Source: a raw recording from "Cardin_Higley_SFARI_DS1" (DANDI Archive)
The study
MeCP2 regulates gene expression; its loss causes Rett syndrome and its excess MECP2 duplication syndrome. The collection used widefield calcium imaging of the neocortex in awake, head-fixed mice to compare large-scale activity in control, MeCP2 knock-down and MeCP2 overexpression animals.

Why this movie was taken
It is one recording of many, from the CRISPR control group (male mouse 105); the clip was not chosen for its content. The dorsal neocortex, both hemispheres, is seen from above. GCaMP brightens with pooled neural activity; each pixel pools many cells. The authors corrected for blood-flow effects, but changes along the midline and rear veins are likely residual blood signal, and mottling is noise. Left: fluorescence, fixed contrast, gamma 0.7. Right: dF/F against each pixel's clip mean, smoothed, -1.6% (black) to +2.2% (white), so grey levels are relative to this clip only. 200 frames, 0.3 s apart, each averaging 3 raw frames, 0 to 59.7 s, an excerpt of a longer session. Every 4th line was used and enlarged, so fine detail is lost. No motion or bleaching correction was added for the clip. Orientation may be rotated or mirrored; scale not recorded. No stimulus is listed. Wheel speed reads 0 throughout; face movement is low, 5 to 24 on a 0-100 session scale (2 s means).

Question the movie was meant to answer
How does cortical activity vary over space and time in an awake control mouse that is not running, and how do the two hemispheres compare?

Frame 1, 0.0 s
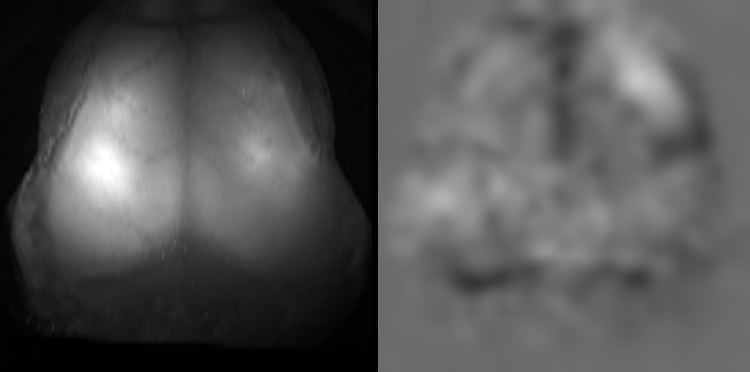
The dorsal neocortex of this awake mouse is a sheet of connected motor, somatosensory, association and visual areas, with the two hemispheres linked by callosal axons. When neurons fire, calcium enters through voltage-gated channels and GCaMP brightens, so each pixel reports the summed activity of many cell bodies and processes. In other awake mice, such activity waxes and wanes with arousal and small movements even without a stimulus, and matching areas often rise together. This control recording asks how far that holds in a mouse that is not running, as a reference for animals with too little or too much MeCP2.

At the start, the cortex is mostly near its clip average, with modest, local activity rather than a cortex-wide event. The strongest rise is an elongated patch in the anterolateral cortex of the hemisphere with dimmer resting fluorescence, probably frontal motor or neighbouring sensory cortex; its counterpart is only weakly raised. The other hemisphere has a fainter lateral rise farther back, so the two sides are not closely matched now. Its brighter resting GCaMP probably reflects expression or illumination, not more firing. Low signal along the midline and rear veins is likely residual blood signal.

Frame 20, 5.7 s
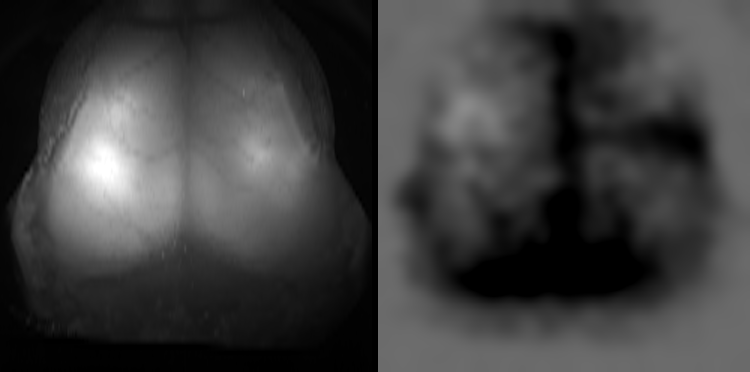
The cortex swings between high and low pooled activity within a few tenths of a second, with no running to account for it. The frontal patch strengthens at 0.3 s and is gone by 0.6 s, fast enough for firing to have dropped and GCaMP to have released its calcium. Frontal cortex sinks by 1.8 s, but at 2.4 s posterior cortex, probably visual and association areas, becomes strongly and almost equally active on both sides. Within another 0.6 s most of the cortex is below its clip average. Compact lateral patches, probably somatosensory, then rise in matching places at 4.2 s, and activity moves into posterolateral and posterior cortex by 4.8 to 5.1 s. Callosal links or shared thalamic and neuromodulatory drive could pair the sides; these frames cannot say which.

By 5.7 s that rise has collapsed, leaving a modest anterolateral remnant only in the brighter hemisphere. The midline and rear loss, deep from 1.5 s, probably reflects blood in the large veins and sinuses, although it shrinks at 5.1 s and returns within 0.6 s, so it is not purely slow. The lateral low band in the dimmer hemisphere may be partly vascular too, so this drop is not purely reduced firing.

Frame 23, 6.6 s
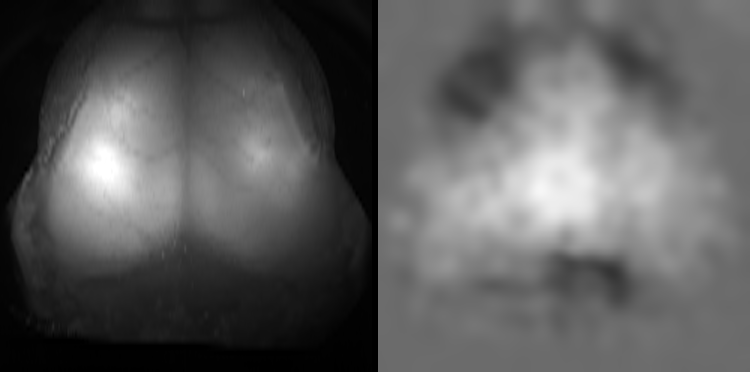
Much of the posterior and medial cortex now becomes active together on both sides. Frontal cortex first dips at 6.0 s as the anterolateral rise in the brighter hemisphere fades, while posteromedial cortex is already recovering. By 6.3 s that region is slightly above its clip average, and within the next 0.3 s the rise strengthens and spreads laterally and forward along the midline. It probably covers retrosplenial, medial parietal and neighbouring sensory areas. Anterolateral frontal cortex stays low in both hemispheres, so this is a regional shift, not a uniform cortex-wide rise.

The hemispheres match better than before, as callosal coupling or a common thalamic or neuromodulatory input could produce. The abrupt lateral spread fits synchronized firing better than slow blood-flow change alone. However, the peak straddles the midline, where signal was strongly depressed at 5.7 s, and the rear loss shrinks alongside it, so residual blood signal may exaggerate the central peak.

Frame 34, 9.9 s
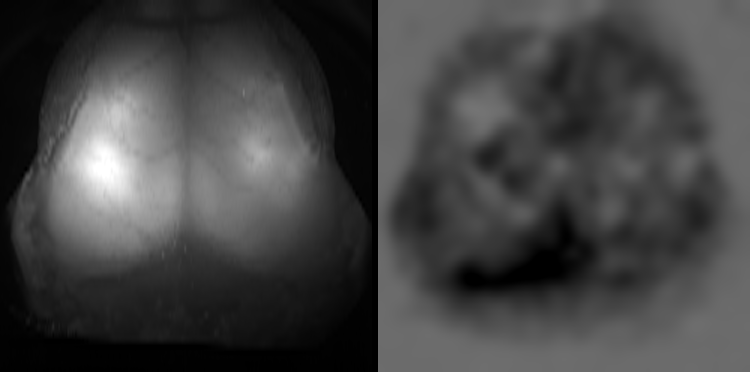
Activity spreads briefly across nearly the whole cortex, then shifts among anterolateral, lateral and posteromedial areas. At 6.9 s the posteromedial rise weakens as frontal cortex, low 0.3 s earlier, joins it, so almost all of both hemispheres is modestly raised. By 7.2 s posterior cortex has fallen and mainly frontal areas stay active on both sides; these largely fade by 7.8 s. From 8.1 to 8.4 s compact lateral patches become active in matching places, probably face or whisker somatosensory cortex. They then diverge: by 8.7 s the strongest activity in the dimmer hemisphere lies farther forward, while the brighter one keeps its lateral patch. Shared input could start both sides, with local circuits then shaping each differently. A brief whisker or face movement is possible, since 2 s averages could hide one.

Lateral areas fall at 9.0 s, and at 9.3 s posteromedial cortex rises again. The rear-vein loss also shrank at 7.8 s without a comparable rise, so blood alone is a weaker explanation. By 9.9 s most cortex is below average; the deep rear loss, now greater beside the brighter hemisphere, is probably partly vascular.

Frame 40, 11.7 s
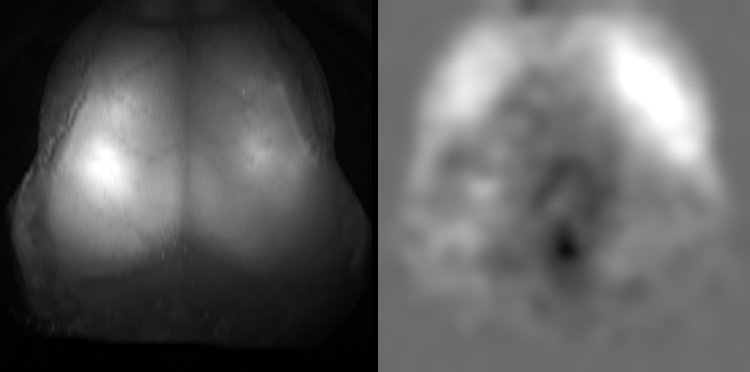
Activity passes from posterior to anterolateral cortex, ending in the strongest frontal event so far. Nearly all cortex is quiet at 10.2 s, then posterior areas recover first. By 10.8 s they are active on both sides, probably visual and neighbouring association cortex, while anterolateral cortex stays low, and that low persists longest in the brighter hemisphere. Posterolateral areas remain raised at 11.1 s, then fade as frontal activity starts: the dimmer hemisphere leads at 11.4 s, and by 11.7 s both sides have a broad anterolateral rise, reaching the display ceiling in the dimmer one.

This could be a wave relayed through corticocortical axons, or separate thalamic or neuromodulatory drive to each region. The matching frontal rise suggests shared or callosal input, and the dimmer side's lead suggests different local excitability. If these are orofacial motor areas, a small face movement is possible.

The rear edge beside the brighter hemisphere swings from a deep loss at 9.9 s to a gain at 10.8 s. Over that 0.9 s, residual blood signal or slight brain movement could contribute, and may inflate the neighbouring posterior rise on that side.

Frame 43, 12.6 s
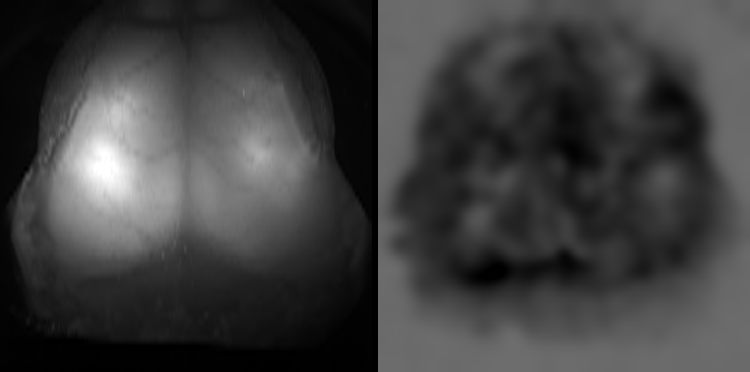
The frontal event ends quickly and gives way to low activity across the cortex. It retreats from its posterolateral end first: by 12.0 s the remaining rise is confined to frontal cortex, and by 12.3 s to a weak, more medial remnant that is stronger in the dimmer hemisphere. Lateral areas, probably somatosensory, have meanwhile dropped below average in matching places on both sides. By 12.6 s nearly all cortex is low, and the dimmer hemisphere's anterolateral area has swung from the strongest rise to one of the deepest lows.

Neurons probably lost a shared excitatory drive, with local inhibition or adaptation perhaps deepening the low where activity had been greatest. The paired lateral drops fit callosal or common subcortical input. Blood flow rises after strong activity and absorbs more light, so an imperfect correction could add to the frontal low, though the abrupt cortex-wide fall from 12.3 to 12.6 s is fast for blood alone. The loss along the rear edge has returned and remains ambiguous.

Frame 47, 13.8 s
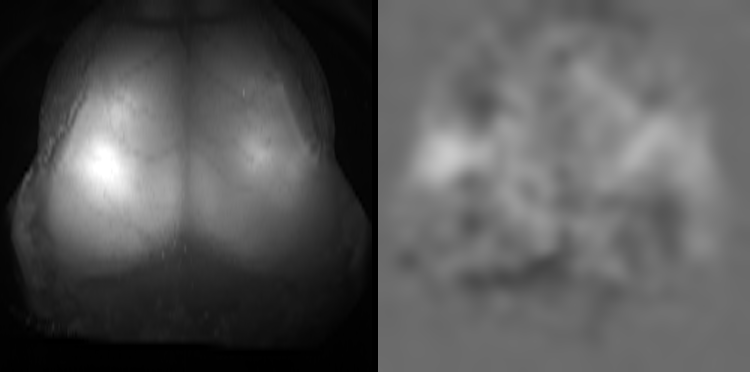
The cortex passes through a second, deeper trough and then recovers, led by lateral areas. After a partial, patchy rise at 12.9 s, activity falls again by 13.2 s, most in frontal and anterolateral cortex on both sides, where the display floor is reached. These overlap the areas active at 11.7 s, which fits adaptation or inhibition after that event. Their rebound within 0.3 s makes lingering blood-flow change alone less likely.

At 13.5 s a compact lateral patch, probably face or whisker somatosensory cortex, becomes active in the brighter hemisphere, with a weaker counterpart opposite, while posteromedial cortex stays low. By 13.8 s that cortex has recovered to about average or slightly above, and the dimmer hemisphere's lateral rise has broadened and strengthened. A shared drive may lift both sides while local circuits set their timing and strength. The fall and return resemble synchronized network fluctuations, but 0.3 s sampling cannot establish a rhythm. The persistent rear-edge low remains ambiguous.

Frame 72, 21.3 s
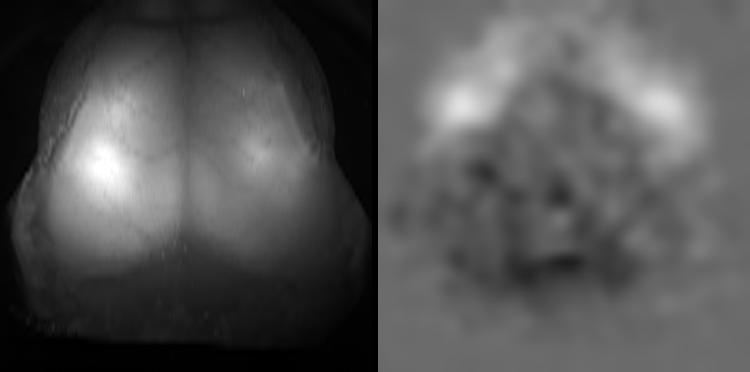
The cortex produces its strongest near-global rise so far, within a run of brief events that recruit different areas. Posterior, medial and lateral cortex rise together at 14.1 s, and frontal cortex joins and dominates at 14.4 s. Frontal areas are active again on both sides at 15.6 s. At 16.2 s almost all of both hemispheres rises, by about 1.1% on average. Such breadth and symmetry suggest a shared drive, such as thalamic or arousal-related neuromodulatory input, reinforced by callosal axons. Matching lateral spots, probably face or whisker somatosensory cortex, barely join, which argues against a simple brightness shift, though residual blood signal could contribute. By 16.8 s anterolateral cortex is deeply low on both sides, as adaptation or inhibition could produce, and by 17.4 s most cortex is near average.

Activity then becomes regional. At 18.9 s anterolateral cortex is active mainly in the brighter hemisphere, and by 19.5 s on both sides. At 20.4 s lateral foci become strongly active on both sides over a broad posterior rise, the larger focus in the dimmer hemisphere, so the lateral areas can also lead. Frontal cortex then rises on both sides at 20.7 s and, closely matched, again at 21.3 s while posterior cortex is below average. This resembles 11.7 s and may be a recurring frontal motor or orofacial network. The deep posterior midline low at 20.1 s is probably partly vascular.

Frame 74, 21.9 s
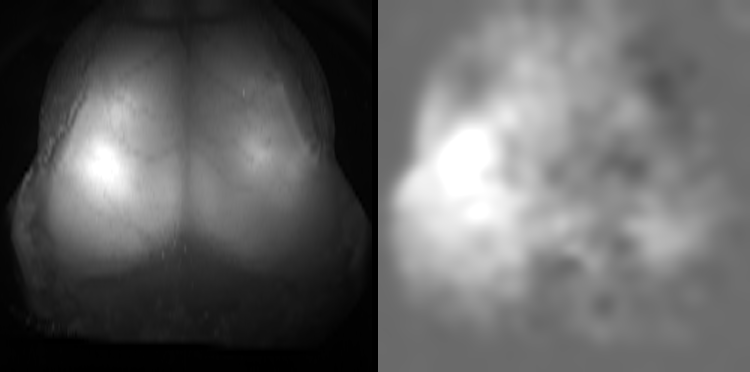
The brighter hemisphere produces the clip's most one-sided event so far, just after the closely matched frontal rise. That frontal activity falls by about half on both sides by 21.6 s, while lateral and posterolateral cortex of the brighter hemisphere climbs slightly above average. By 21.9 s a lateral focus there, probably whisker or other somatosensory cortex, reaches the display ceiling, and a broad rise surrounds it, extending toward visual areas. The dimmer hemisphere shows only a modest posterolateral rise, and part of its anterolateral cortex has dropped below average.

Callosal coupling therefore does not force the two sides to match, at least within 0.3 s. One-sided whisker or body input could start this through the thalamus, with local recurrent excitation spreading it; a spontaneous local burst is equally possible. Resting brightness alone should not cause it, since dF/F is normalised, and brain movement was slight enough to account for only about a tenth of the focus's rise. The posterior midline low deepens, then mostly clears, and remains ambiguous.

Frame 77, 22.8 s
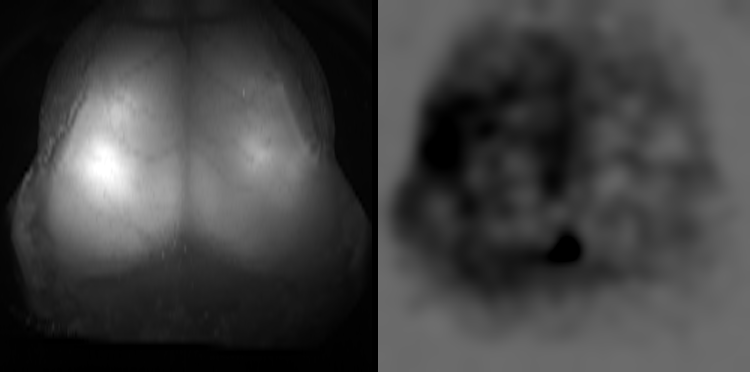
Activity appears in the other hemisphere just after the one-sided event, then gives way to a trough that is also lopsided. By 22.2 s posterior, medial and lateral cortex are active on both sides, though the strongest activity stays in the brighter hemisphere's lateral focus, now a curved band with a weaker inner part; the mirror site rises only modestly. Anterolateral cortex stays low, most clearly in the dimmer hemisphere. Callosal input acts at short latency in awake mouse auditory cortex, where it inhibits most of the responding excitatory cells (PMC7438056), so this 0.3 s lag more probably reflects slower polysynaptic recruitment or a later shared drive. The mismatch at 21.9 s was therefore a difference in both timing and strength.

By 22.5 s most cortex is near average, and by 22.8 s the brighter hemisphere is deeply low, reaching the display floor just in front of and partly over the former focus. The dimmer side falls less. Adaptation or inhibition after strong firing fits this asymmetry, though imperfect blood correction could deepen it. The compact posterior midline low is probably partly vascular.

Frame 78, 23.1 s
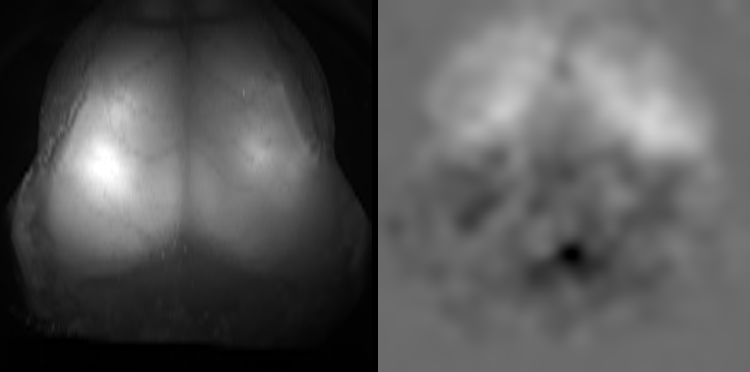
The frontal network switches back on in both hemispheres, pulling anterolateral cortex out of the trough within one 0.3 s step. In the brighter hemisphere, tissue that lay at the display floor at 22.8 s is now above average. The dimmer side rises from a shallower low and reaches the higher level, most strongly at the lateral end of its band. The two bands roughly mirror each other, as at 11.7 and 21.3 s, which strengthens the case for a recurring motor or orofacial network with callosal or common subcortical drive.

Cortex behind the bands stays at or below average, so this is not a global rebound. The brighter hemisphere's former lateral focus has recovered only to about average, with its posterior part still low, which fits lingering local adaptation or inhibition. The frontal swing is too fast for blood flow alone, so the frontal part of the 22.8 s trough was probably mostly neural; the persistent posterior midline low remains probably vascular.

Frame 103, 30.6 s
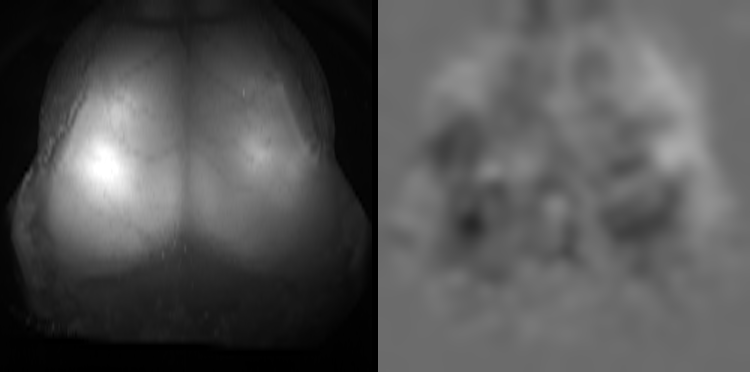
The frontal network peaks and gives way to activity across most of the cortex, after which the lateral sensory areas act on their own. Frontal cortex is most active at 23.4 s, closely matched across the hemispheres. By 23.7 s medial and posterior areas have risen too, but compact lateral areas, probably face or whisker somatosensory cortex, stay near average on both sides, as at 16.2 s. By 24.3 s paired anterolateral lows have replaced the frontal rise, consistent with adaptation or inhibition.

At 27.0 s the lateral patches are active on both sides, more strongly in the dimmer hemisphere, while posterior and medial cortex is low. A separate thalamic drive, perhaps from a small whisker or face movement, could explain both patterns, though neither movement nor thalamus is seen here. At 28.5 s the dimmer hemisphere's lateral area becomes strongly active almost alone, and by 28.8 s much of that hemisphere is raised. This mirrors the 21.9 s event, though more weakly, so either side can act first. By 29.7 s the brighter hemisphere is the more active one.

By 30.6 s anterolateral cortex is weakly raised and posterolateral cortex low on both sides. The lateral patch is active in the dimmer hemisphere while its counterpart is low, so the pairing at 27.0 s was transient.

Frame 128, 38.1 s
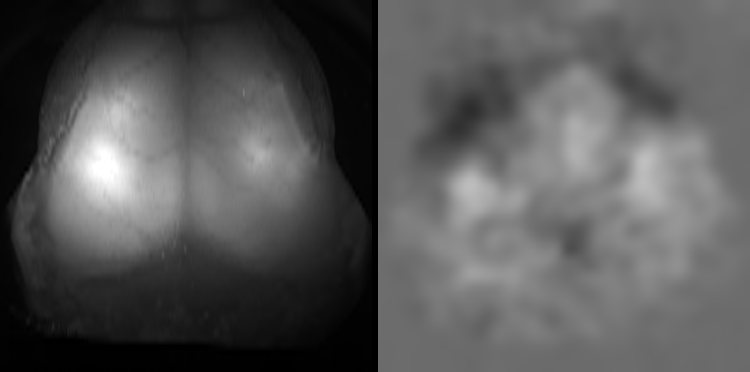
A brief burst shifts from frontal to lateral and posterior cortex on both sides, after which lateral sensory areas alternate between one-sided and paired activity. Anterolateral cortex is active in both hemispheres at 30.9 s. By 31.2 s lateral and posterior areas dominate, strongest at the dimmer side's lateral focus, and by 31.5 s medial and posterior cortex remain raised. Corticocortical relay or separately timed drives could give this order. Nearly all cortex is low at 32.1 s.

The lateral areas are low on both sides at 33.0 s. From 34.2 s only the dimmer hemisphere's patch is active; its counterpart starts to rise at 34.8 s and is the stronger by 35.1 s. That lag is much too long for direct callosal conduction, so separate input or local excitability is likelier. After a pause at 35.4 s, compact patches rise together at 35.7 s. At 36.9 s the dimmer side's patch is again active alone, while most other cortex is low, most deeply in the brighter hemisphere.

By 38.1 s both hemispheres have lateral foci closer to the midline than at 35.7 s, probably in neighbouring somatosensory territory, and medial frontal cortex is raised, perhaps secondary motor and cingulate areas. Anterolateral cortex is low on both sides, so frontal cortex does not act as one unit. Residual blood signal could affect the midline rise and probably contributes to the deep posterior midline low at 35.7 s.

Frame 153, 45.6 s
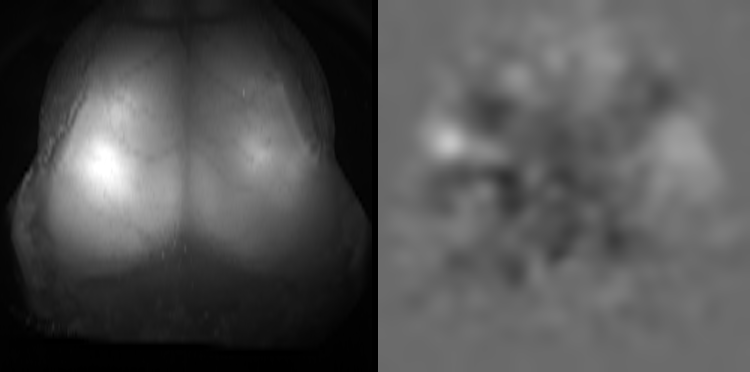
The frontal and lateral sensory networks each swing from low to high, at different times. Lateral areas, probably face or whisker somatosensory cortex, are active at 38.4 to 38.7 s, first mainly in the dimmer hemisphere and then on both sides. At 39.3 s anterolateral frontal cortex is deeply low on both sides, reaching the display floor in the dimmer hemisphere and extending into its lateral area, while posterior cortex is modestly raised. By 40.2 s this has reversed, with a strong frontal rise over quieter central and posterior cortex. No frontal burst preceded the low, so adaptation after strong firing cannot explain its frontal part, although it could contribute where lateral cortex had just been active. Loss of a shared thalamic or neuromodulatory drive, followed by rebound, is an alternative.

The brighter hemisphere's lateral area is active almost alone at 41.1 to 41.4 s and has the deeper low 0.6 s later, consistent with local adaptation. Lateral areas are low on both sides at 43.2 s while frontal cortex begins a modest rise. Frontal cortex then falls deeply at 44.1 s, and the lateral areas are active together at 44.4 s, more strongly in the brighter hemisphere. They drop below average by 45.3 s and return at 45.6 s, as a compact focus in the brighter hemisphere and a broader one opposite, perhaps through different local inhibition or input.

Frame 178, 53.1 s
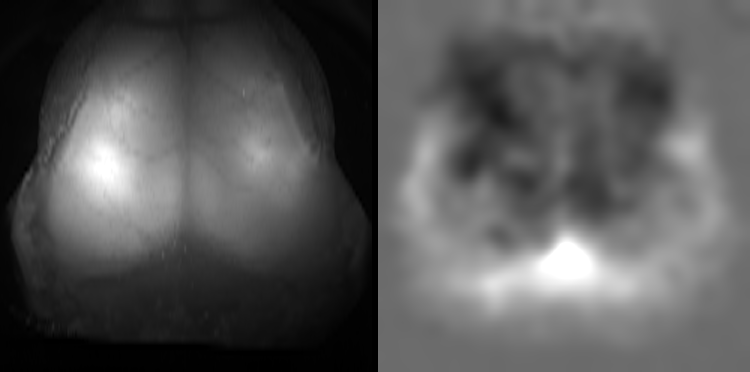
The frontal network fires once more as a bilateral unit, while a separate, slower signal builds at the back. Lateral areas are active on both sides at 46.2 s but low by 46.8 s. At 48.0 s anterolateral frontal cortex is strongly active and closely matched across the hemispheres, bordered by low lateral patches, probably somatosensory. The frontal rise collapses within 0.3 s, and by 48.9 s lateral areas are active on both sides. This again fits a shared frontal drive, with sensory areas controlled separately. The lateral pairing then breaks, first toward the dimmer hemisphere at 50.1 s, then toward the brighter one at 50.7 s, when the opposite frontal and lateral cortex is low. Posterior cortex rises broadly at 51.3 and 51.9 s.

The rear midline starts rising at 47.4 s, before the frontal event, and stays near the display ceiling from 48.6 to 53.1 s while neighbouring cortex changes repeatedly. This persistence over the large veins suggests residual blood signal, perhaps less light absorption as blood volume falls, rather than sustained firing. The raised rear and lateral margins at 53.1 s may share that origin; the paired frontal lows are more probably neural.

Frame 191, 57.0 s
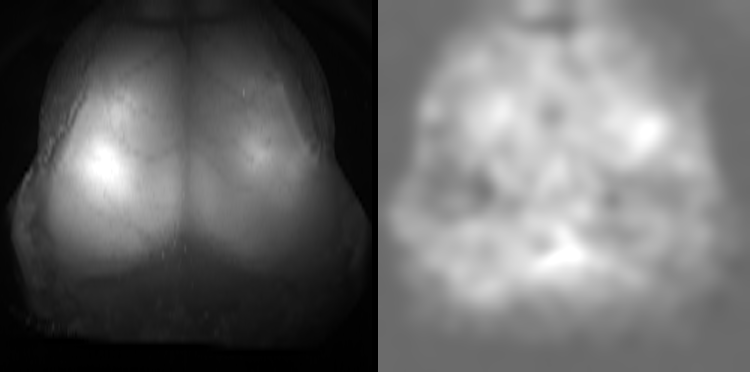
The cortex ends this interval in its most complete rise so far, preceded by frontal activity. A modest near-global rise lifts the paired frontal lows by 53.4 s and lasts to 54.0 s. It retreats to frontal cortex, nearly matched at 54.6 s and mainly in the brighter hemisphere by 55.2 s, so this network does not always act bilaterally. After a cortical low at 56.1 s, both sides have frontal bands at 56.4 s, stronger in the dimmer hemisphere, and at 56.7 s the brighter hemisphere's band is the stronger; posterolateral and central areas are low. By 57.0 s virtually all cortex is raised, strongest at a lateral frontal focus in the dimmer hemisphere.

Frontal neurons may have recruited other areas through corticocortical axons, but a later thalamic or arousal-related drive could produce the same order. The lateral areas that barely joined at 16.2 and 23.7 s are clearly raised here, so their sparing is not a fixed feature of broad rises. The least active patch, in the brighter hemisphere, lies behind them in cortex that was already low at 56.4 s.

The posterior midline signal mostly shrinks, unevenly, until 56.7 s while the cortex fluctuates, supporting a slow blood component; its re-expansion at 57.0 s may include neural activity.

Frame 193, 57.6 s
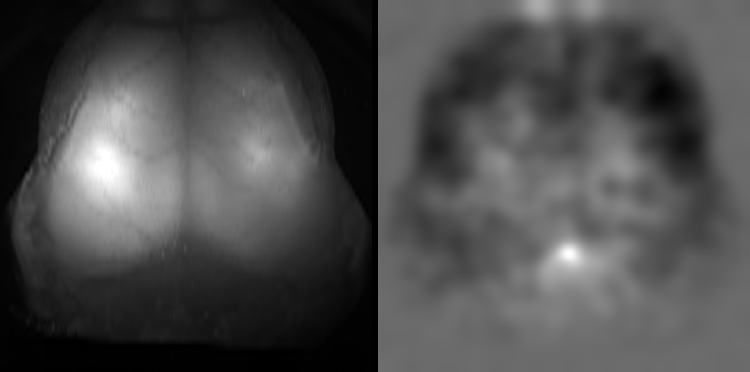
The near-global rise ends from the front and outer edges inward, and the frontal network flips into a deep low. By 57.3 s anterolateral cortex has fallen to average or below on both sides, while activity persists centrally, probably in medial motor, somatosensory and parietal areas. The dimmer hemisphere's lateral frontal focus weakens as a smaller one appears behind and medial to it. By 57.6 s central cortex is near average, and paired anterolateral areas are low, reaching the display floor in the dimmer hemisphere.

This order could reflect activity passing backward through corticocortical axons, or a shared drive withdrawn from frontal areas first. The deepest low lies in front of and lateral to the 57.0 s focus, in cortex that had been strongly active at 56.4 s, so local adaptation or inhibition is plausible there; lost thalamic drive may contribute.

The posterior midline stays high as the cortex falls, making residual blood signal the likelier explanation for much of its 57.0 s rise.

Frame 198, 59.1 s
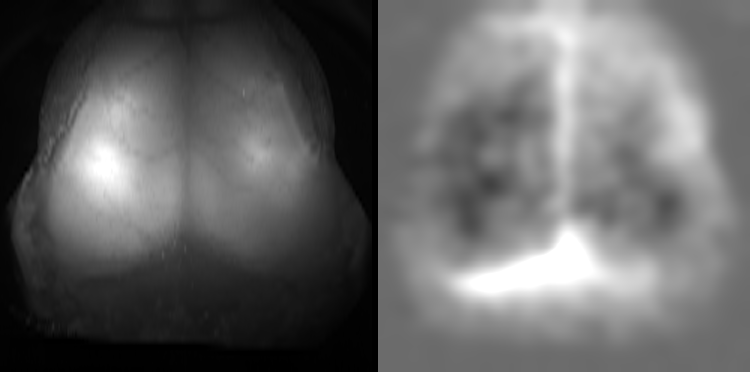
The cortex falls into a brief, near-global trough, then a slower, probably vascular signal takes over. By 57.9 s the low covers both hemispheres, deepest in the dimmer one's anterolateral cortex, as if neurons had lost a shared drive. Frontal cortex returns to about average by 58.2 s, while a lateral low in the dimmer hemisphere persists to 58.5 s, perhaps through local inhibition.

From 58.2 s the midline and rear edge rise steadily, tracing the course of the sagittal and transverse venous sinuses while the cortex between stays average or low. This follows the 57.0 s rise by one to two seconds, a plausible delay for blood flow coupled to neural activity. I earlier suggested falling blood volume; overcorrection of increased blood is equally possible, and slight brain movement could contribute.

By 59.1 s the dimmer hemisphere's lateral margin rises within 0.3 s while central cortex opposite stays low. That may be renewed one-sided firing, but the raised rim around both hemispheres makes it uncertain.

